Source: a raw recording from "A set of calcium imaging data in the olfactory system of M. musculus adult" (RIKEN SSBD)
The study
Two-photon GCaMP imaging at several stages of the living adult mouse olfactory system, comparing activity during nasal airflow and during odors at several dilutions.

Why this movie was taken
It is one trial of a concentration series that also includes blanks, other dilutions and a valeraldehyde mixture. The mouse is tracheotomized and artificially sniffed, one cycle per 0.6 s (inferred). The label is read as a mixture containing benzaldehyde, 1:900; its proportions are unknown. GCaMP3 reports calcium in mitral/tufted cells of the olfactory bulb, probably their dendrites in glomeruli (inferred). Both panels show the same 509 x 24 µm strip, 0.66 µm per pixel, enlarged 3x. Top: fluorescence in gray. Bottom: dF/F against the mean of 48-53 s; black no change, red +30%, yellow +80%, white +150% or more, blue -25%, cyan -50%. There are 207 frames, 0.106 s apart, each the mean of 3 scans, covering 48.0-69.8 s of a 73 s recording. Odor times were not recorded; onset near 55 s is inferred from sampled trials of the series, and offset is unknown. The 4 µm blur in the lower panel limits fine detail; detector offset is not subtracted, and motion and bleaching are uncorrected, so drift can mimic change.

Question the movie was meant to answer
Does the calcium signal in this strip change during the trial, and if so where, when and in which direction?

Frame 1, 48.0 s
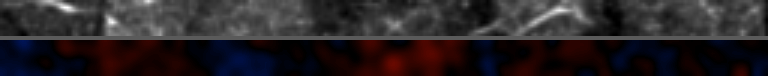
The mitral and tufted cells in this strip are the olfactory bulb's output neurons. Each usually sends one apical dendrite into a glomerulus, where it branches and receives glutamate from the axons of sensory neurons sharing one odorant receptor. That excitation opens calcium channels and receptors, and GCaMP3 brightens as calcium rises, while periglomerular and granule cell inhibition can silence the same cells. The mottled, brighter patches separated by darker gaps are probably dendritic tufts in several glomeruli, and the thin bright curved process resembles a single dendrite, though a strip 24 µm wide cannot show whole glomeruli.

Because air is drawn through the nose every 0.6 s, sensory neurons may be driven by airflow itself, since they also respond to air pressure in other work (PMC8007577). The trial asks what a benzaldehyde-containing mixture adds to or takes from this ongoing activity.

For now the cells appear to be at rest or in airflow-driven activity, about 7 s before the inferred odor onset. Calcium sits slightly above its pre-odor mean in the dim neuropil beside the curved process, by about 5-10%, and slightly below it in neighboring patches. Such small, opposed deviations could be sniff-phase activity, noise or slight motion; one frame cannot tell.

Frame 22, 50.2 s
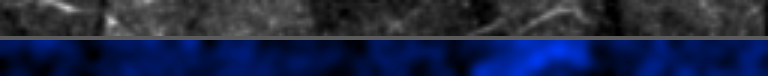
The mitral and tufted cells are pulsing with the sniff rhythm, still about 5 s before the inferred odor onset, and nothing sustained has begun. Calcium in every patch peaks at 48.7, 49.3 and 49.9 s and is low at 48.4, 49.1, 49.6 and 50.2 s, one cycle per 0.6 s, by about 5-10% either way. All patches crest together within about 0.05 s. The same rhythm fills a blank trial of this mouse, so it needs no odor. It probably reflects airflow exciting pressure-sensitive sensory axons once per sniff, as sniff-locked mitral/tufted signals appear in clean air in other work (PMC3610170). A mechanical pulse moving the brain at the same rate could add to it.

The tuft around the curved process also drifts on its own: from about 20% above the mean at 48.7 s it sinks over three sniffs to about 10-20% below now, its small peaks continuing on the way. At 49.9 s it is low while neighbors are high, so a uniform brightness change cannot explain it. Its tuft probably belongs to a separate glomerulus with slowly varying input, though a local focus drift remains possible.

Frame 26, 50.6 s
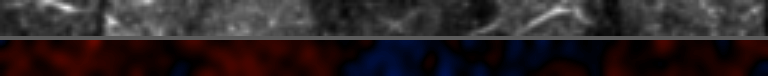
The mitral and tufted cells complete one more sniff-locked pulse, still well before the inferred odor onset. Most patches go from about 5-10% below the mean at 50.2 s to about 3-11% above it at 50.5 s, then begin to fall. This peak follows those at 48.7, 49.3 and 49.9 s at the same 0.6 s interval, which strengthens the case for airflow-driven sensory input.

The tuft around the curved process peaks with its neighbors but starts from a deeper trough, so it crosses the mean slightly later, at 50.5 s, and returns to just below it by 50.6 s. It is recovering from a slow dip; its sniff timing is not different. The dim neuropil pulses most weakly, between about 6% below and 3% above its mean. These swings take about 0.3 s, which GCaMP3 can follow if its decay half-time is near 0.13 s, as inferred from measurements at 37 °C in solution (PMC4630588). Their speed alone therefore does not point to focus shifts.

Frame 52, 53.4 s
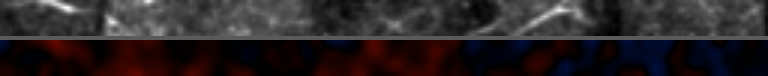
The mitral and tufted cells keep pulsing once per sniff, with no sustained rise or fall before the inferred odor onset. Calcium peaks at 51.1, 51.7, 52.3 and 52.9 s and drops between, so the lows at 51.4, 52.0, 52.6 and 53.2 s are the troughs of the same 0.6 s cycle. The pulses stay small, about 5-13% above the mean at peaks and 3-12% below in troughs. Their regularity fits airflow-driven input better than random focus shifts or laser flicker.

The patches differ in strength more than in timing. At 52.9-53.0 s the tuft around the curved process and part of the large bright patch rise about 10-14%, while the dim neuropil between them and the patch beyond the process stay within about 4% of the mean. This probably reflects separate glomeruli whose input varies from sniff to sniff. The curved-process tuft has also recovered from its slow dip near 50.2 s, averaging about 5% above its mean around 52 s, and shows that slow local drifts occur without odor.

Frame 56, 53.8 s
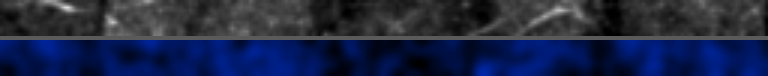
The mitral and tufted cells pass from one sniff-locked peak into the next trough, still about 1 s before the inferred odor onset. Calcium is about 3-6% above the mean at 53.5 s in the large bright patch, dim neuropil and near end, one sniff after the previous peak, and by 53.8 s most patches are about 8-11% low. The curved-process tuft and the patch beyond it hardly rise above their means on this sniff. The dim neuropil falls least, and unsubtracted offset would blunt changes in such dim tissue.

This low is the ordinary trough of the 0.6 s cycle that has repeated since 48 s, about as deep as those at 49.6 and 52.0 s. It probably marks the pause between airflow-driven bursts of glutamate, perhaps sharpened by local inhibition. Rhythmic brain movement driven by the airflow could contribute, but a slower three-sniff rhythm is not present. The trough is not odor-evoked suppression.

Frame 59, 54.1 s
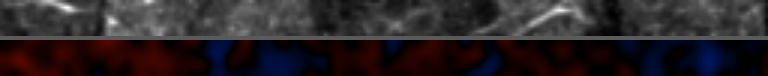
The mitral and tufted cells recover from the shared low within about 0.2-0.3 s, so that dip was a sniff trough and not the start of lasting suppression. Calcium first returns to the mean in the dim neuropil at 53.9 s. By 54.0 s it also passes the mean in the half of the large patch farther from the neuropil and around the curved process, and by 54.1 s the near end joins them, all only about 3-5% high. This comes 0.6 s after the 53.5 s peak, as expected if airflow releases glutamate once per sniff.

The recovery is uneven. The half of the large patch nearer the dim neuropil and the patch beyond the curved process peak at the same moment but stay about 2-3% below their means. The large patch may therefore contain tufts of two glomeruli with different input or inhibition, rather than one. The differences are very small, and nothing here suggests an odor response.

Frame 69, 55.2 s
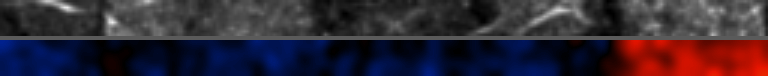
The mitral and tufted cells whose dendrites fill the patch beyond the curved process now appear to begin an odor response. Calcium there goes from about 6-7% below its mean at 55.0-55.1 s to about 20-25% above within the next 0.1 s, already larger than any earlier sniff pulse. The rise stops at the dark gap beside the curved process, while tissue on the other side stays near or slightly below the mean. Fine structures within the patch brighten in place, so focus shift or laser flicker is an unlikely cause.

Sensory axons carrying a receptor for a mixture component are probably releasing glutamate here, exciting together the tufts that share one glomerulus. The timing fits the inferred onset, though one frame cannot show whether the rise will last.

Elsewhere, the sniff cycle continues, with lows at 54.4 and 55.0-55.1 s around a weak peak at 54.7 s. These lows match earlier troughs and do not establish inhibition.

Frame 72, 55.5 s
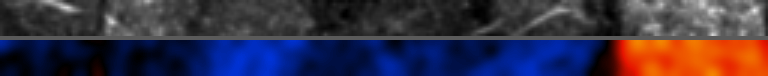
The mitral and tufted cell dendrites in the patch beyond the curved process are now clearly activated. Calcium jumps from about 22% to 50-55% above the mean by 55.3 s, holds at 55.4 s and eases to about 45% by 55.5 s. This rise and early slackening would fit one strong burst of glutamate from sensory axons during a single odor-laden sniff. The whole patch rises together up to the dark gap, as expected if its tufts share one glomerulus.

The half of the large patch nearer the dim neuropil meanwhile sinks steadily to about 17% below its mean, missing its usual sniff peak and going deeper than any earlier trough, which reached about 11%. The curved-process tuft falls to about 14% low and the dim neuropil to about 9%, also its lowest so far. The other half of the large patch keeps a weak sniff peak at 55.3 s, which strengthens the case for two glomeruli there. Opposite changes rule out uniform flicker. Several glomeruli therefore seem to lose activity as one gains it, through inhibition from interneurons or through less sensory drive, though it is too early to know whether the lows will last.

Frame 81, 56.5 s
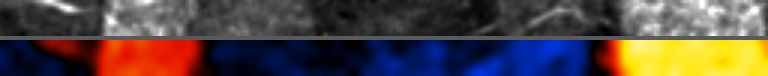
The odor response is now recruiting a second glomerulus and following the sniff rhythm. Tufts in the half of the large patch farther from the dim neuropil rise to about 28% above their mean at 55.8 s, fall almost to baseline by 56.2 s and climb to about 35% by 56.5 s. The patch beyond the curved process peaks at the same moments, near 90%, but keeps about 60% between peaks. Peaks 0.6 s apart suggest a fresh burst of glutamate from sensory axons with each odor-laden sniff. The farther tufts probably have stronger or longer-lasting input, so their calcium does not clear between sniffs. The bright process at the near end rises in step, perhaps as a dendrite of the second glomerulus.

The other half of the large patch does the opposite, confirming two functional units: it sinks to about 20% below its mean at 55.7 s and only returns to about 4% low at the 56.5 s peak. The dim neuropil sits about 10% low and nearly stops pulsing, and the curved-process tuft stays about 15-20% low. Odor thus suppresses three neighbors while exciting two. Interneuron inhibition could do this, but in other work such suppression nearly always came with less glutamate release onto the same cells (PMC8059884), so reduced sensory drive is equally plausible.

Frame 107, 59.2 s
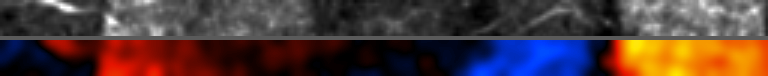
The odor now holds neighboring glomeruli in opposite states. Mitral and tufted cell tufts beyond the curved process pulse once per sniff, peaking near 85-90% above their mean at 57.0, 57.6, 58.2 and 58.8 s, while the troughs sink slowly from about 60% to 50%. The second glomerulus and the bright near-end process pulse in step, the glomerulus between about 12-18% and 37-42%, so sensory axons probably keep delivering glutamate with each sniff.

The curved-process tuft remains about 11-21% low throughout, about four sniffs in all, with its own sniff pulses reduced. Its process stays sharp and in place, making a focus shift less likely. The tuft also drifted low for about a second near 50.2 s, so size alone does not prove suppression, but its timing here matches the odor and similar falls follow onset in three other odor trials of this mouse. The other half of the large patch and the dim neuropil escape their early suppression: the neuropil returns to baseline by about 58.5-59 s, and the half climbs sniff by sniff until its peaks reach about 16%. Inhibition or adaptation of their input may be relaxing while the odor continues.

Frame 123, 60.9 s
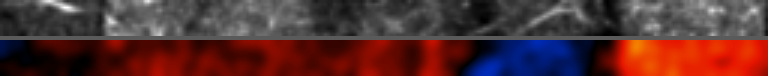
The excited glomeruli still follow the sniff, but each odor-laden sniff now drives the strongest one less. Mitral and tufted cell tufts beyond the curved process peak at about 83%, 76% and 71% above their mean at 59.4, 60.0 and 60.6 s, down from about 90% earlier, and their troughs fall to about 44% and then 36% at 60.9 s. The second glomerulus moves in step but hardly weakens, from 42% to 36% at peaks with troughs near 14%. Sensory adaptation or growing inhibition in the far glomerulus could explain this difference.

The curved-process tuft stays about 9-20% low, least so just after those peaks, as if weak sniff-driven excitation survives. The other half of the large patch now pulses up to 15-18% high, cresting about 0.15 s after the excited pair, whereas before odor all patches crested together. Odor has therefore shifted glomeruli to different sniff phases, which neither flicker nor a shared motion pulse would produce. The dim neuropil begins a steady rise, from about 3% at 60.3 s to 15% at 60.9 s, even as the second glomerulus falls.

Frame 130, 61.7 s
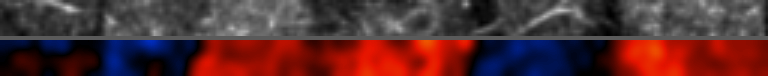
The sniff-locked excitation is collapsing while neighboring glomeruli swing the other way, so the odor is probably leaving. Mitral and tufted tufts beyond the curved process peak at only about 62% above their mean at 61.1-61.2 s, then fall to about 25% by 61.7 s, the lowest since the response built up, and the peak due at that time does not come. The second glomerulus peaks near 20%, reaches baseline by 61.4-61.5 s and sits about 6% below it at 61.7 s, as if its sensory axons have lost their drive.

The other half of the large patch instead rises to about 27% at 61.3 s, and the dim neuropil climbs from 15% to about 27%. Fine structures keep their positions and the neuropil's ring-like profile, faintly visible since the start, brightens in place. The same switch occurs at about the same time in three other odor trials of this mouse, so a chance focus shift is unlikely. A blank trial shows only a single-sniff rise near 61.6 s, perhaps from the airflow valve. These cells probably respond to odor removal, as OFF cells do around glomeruli in other work (PMC3578271), by release from inhibition or returning input. The curved-process tuft touches baseline at 61.2-61.3 s and dips again with the sniff.

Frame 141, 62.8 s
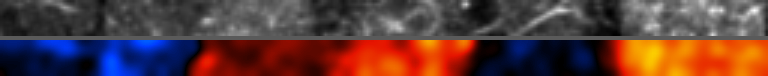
The odor-related activity has reorganized instead of simply fading. Mitral and tufted tufts beyond the curved process bottom at about 19% above their mean at 61.8-61.9 s, then resume pulsing, to about 43% at 62.2 s and 52% at 62.8 s, so their excitation outlasts the switch. The second glomerulus does not rejoin them; it sinks to about 14% below its mean with little sniff pulse left, and the near-end process fades with it, as expected if they are parts of one glomerulus. Lost odor input, lingering inhibition or a calcium undershoot after strong firing could all leave it low.

The dim neuropil climbs further, to about 40%, and no longer falls back between sniffs. The other half of the large patch peaks at 34-37% at 61.9 and 62.5 s, with the curved-process tuft cresting then too, at about 4-11% high, and no longer steadily suppressed. The far tufts now peak about half a sniff cycle away from these neighbors, whereas during strong odor drive they led by only about 0.15 s. Their remaining drive therefore arrives at a different sniff phase, a shift that flicker or a single focus step would not produce.

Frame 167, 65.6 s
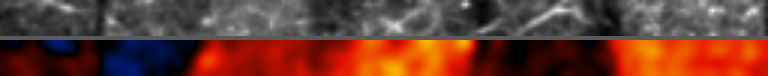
The mitral and tufted cells hold the reorganized state, so it is more than a passing swing. Tufts beyond the curved process stay about 35-55% above the mean, pulsing each sniff about half a cycle away from the large-patch half and curved-process tuft. The dim neuropil stays roughly 35-50% high, dipping to about 28% at 65.0-65.2 s. The second glomerulus remains low but is recovering, from about 12% to 5% below on average, and its sniff pulses are returning. The neuropil is therefore probably a glomerulus excited after the odor, by rebound from its early suppression or by slowly clearing mixture components. Its structures stay within about 0.2 µm of their earlier places, and the same long rise follows odor in three other trials, so a lasting focus shift is an unlikely explanation.

The curved-process tuft is no longer suppressed: each sniff carries it from a trough as deep as 9% low to a peak of about 5-14% high. The other half of the large patch pulses with it, between about 7-20% and 19-35%. Airflow-driven input has returned to these tufts, while the far glomerulus keeps its shifted timing.

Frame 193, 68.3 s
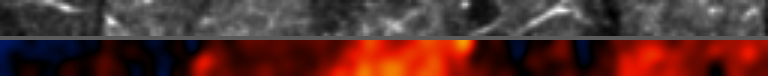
The mitral and tufted cells beyond the curved process are losing their odor-related excitation. Their calcium, still pulsing each sniff, eases from about 40% above the mean on average at 66 s to 32% at 67 s and about 20-30% by 68.2-68.3 s, while fine structures there remain recognizable. This gradual fall fits weakening sensory input plus calcium clearance over several sniffs.

The second glomerulus completes its recovery, from about 7% below its mean on average at 66 s to baseline by 68 s, with normal sniff pulses of about 5% either way. Its undershoot has thus lasted about six seconds, and waning inhibition or recovering airflow input could end it.

The dim neuropil stays about 30-45% high without fading, so its late response outlasts that of the far tufts. Slow removal of a mixture component from the nasal lining or persistent network excitation could hold it up, and nothing here separates these. The curved-process tuft and other half of the large patch dip at 67.0 s, rise by 67.3 s and repeat this at the sniff rate, the first around baseline as before odor, the second around about 16% above it.

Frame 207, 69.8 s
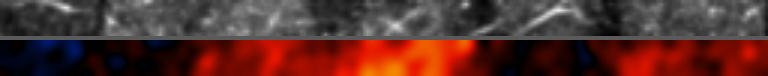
The mitral and tufted cells end the sequence in a changed state, with the far tufts' excitation mostly spent but not gone. Calcium there alternates between about 25% above the mean at 68.8 and 69.3 s and 12% at 69.1 and 69.6 s, ending near 17%, so weak drive once per sniff persists.

The second glomerulus and curved-process tuft do the reverse, low by 3-7% at 68.8 and 69.3 s and about 5-10% high between, as part of their ordinary airflow rhythm. Before odor all patches pulsed together, so the far glomerulus still responds about half a sniff cycle out of step. Shifted timing of residual odor input or of inhibition could cause this; brain movement alone would have to change its effect in one glomerulus only.

The dim neuropil barely joins these swings, staying about 33-41% high, and the neighboring half of the large patch pulses between about 6% and 22%. Their excitation after the probable odor offset near 61 s therefore lasts at least eight seconds. The early odor excitation beyond the curved process remains the strongest response, and this late rise is a second, distinct one.

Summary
Mitral and tufted cells carry the olfactory bulb's output. Their dendrites receive glutamate from sensory axons within glomeruli, while local interneurons inhibit them, and GCaMP3 reports the resulting calcium. From 48 to 55 s, calcium in every patch pulsed together once per 0.6 s sniff, by about 5-10%, as in a blank trial, probably driven by airflow. At 55.2 s tufts beyond the curved process activated, peaking near 90% above baseline by 55.8-56.5 s. A second glomerulus, in the half of the large patch farther from the dim neuropil, joined at 55.7-55.8 s and pulsed to 35-42%. The curved-process tuft fell about 15-20% until about 61 s, while the other half of the large patch and the dim neuropil fell about 20% and 10% and recovered by 58-59 s. Near 61 s, probably at odor offset, the pattern reversed: the second glomerulus dropped to about 14% below baseline, the dim neuropil rose to 35-50% and the other half to about 25%. The far tufts fell to 19%, rebounded to about 50% at 62.8 s in a different sniff phase, and declined to about 17% by 69.8 s, while the neuropil stayed near 35-40% high.

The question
Yes, calcium changes during the trial, in different directions at different places. The increase beyond the curved process is clear: absent at 53.8 s, beginning at 55.2 s, strong at 56.5 s and waning by 68.3-69.8 s. The second glomerulus rises from 55.7 to about 61 s, then undershoots until about 68 s. Decreases follow onset in the curved-process tuft, the other half of the large patch and the dim neuropil. The late rise in the last two, from about 61 s, is also real: tissue structures stay in place and three other odor trials of this mouse show it at the same time. The blank shows no such lasting excitation, only a one-sniff rise near 61.6 s, although its curved-process tuft drifts about 15% low late on. Odor times were not recorded, so onset near 55 s and offset near 61 s remain inferred. Percentages understate the changes, because detector offset was not subtracted.

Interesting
1. Before odor all glomeruli pulse together; during odor the excited pair crest about 0.15 s before the other half of the large patch, and after offset the far tufts shift to roughly the opposite phase. Odor may thus be coded in sniff timing. Confidence in the shift is high, in its cause low. Record airflow, vary sniff rate, and image glutamate release with a sensor in the same glomeruli.

2. Odor first suppresses three patches beside two excited ones. Lateral inhibition could do this, but in other work suppressed mitral/tufted calcium nearly always came with reduced glutamate (PMC8059884). Confidence in suppression is fairly high, in mechanism low. Image sensory axon terminals there, block GABA receptors locally, and add a calcium-insensitive red reference.

3. The dim neuropil goes from suppressed to strongly excited near 61 s and stays so for at least eight seconds. It may be an OFF or rebound response; some mitral/tufted cells signal falling odor concentration in other work (PMC6397952). Confidence in the rise is high, in the OFF reading moderate. Log valve times, vary odor duration, and test single components and airflow steps.

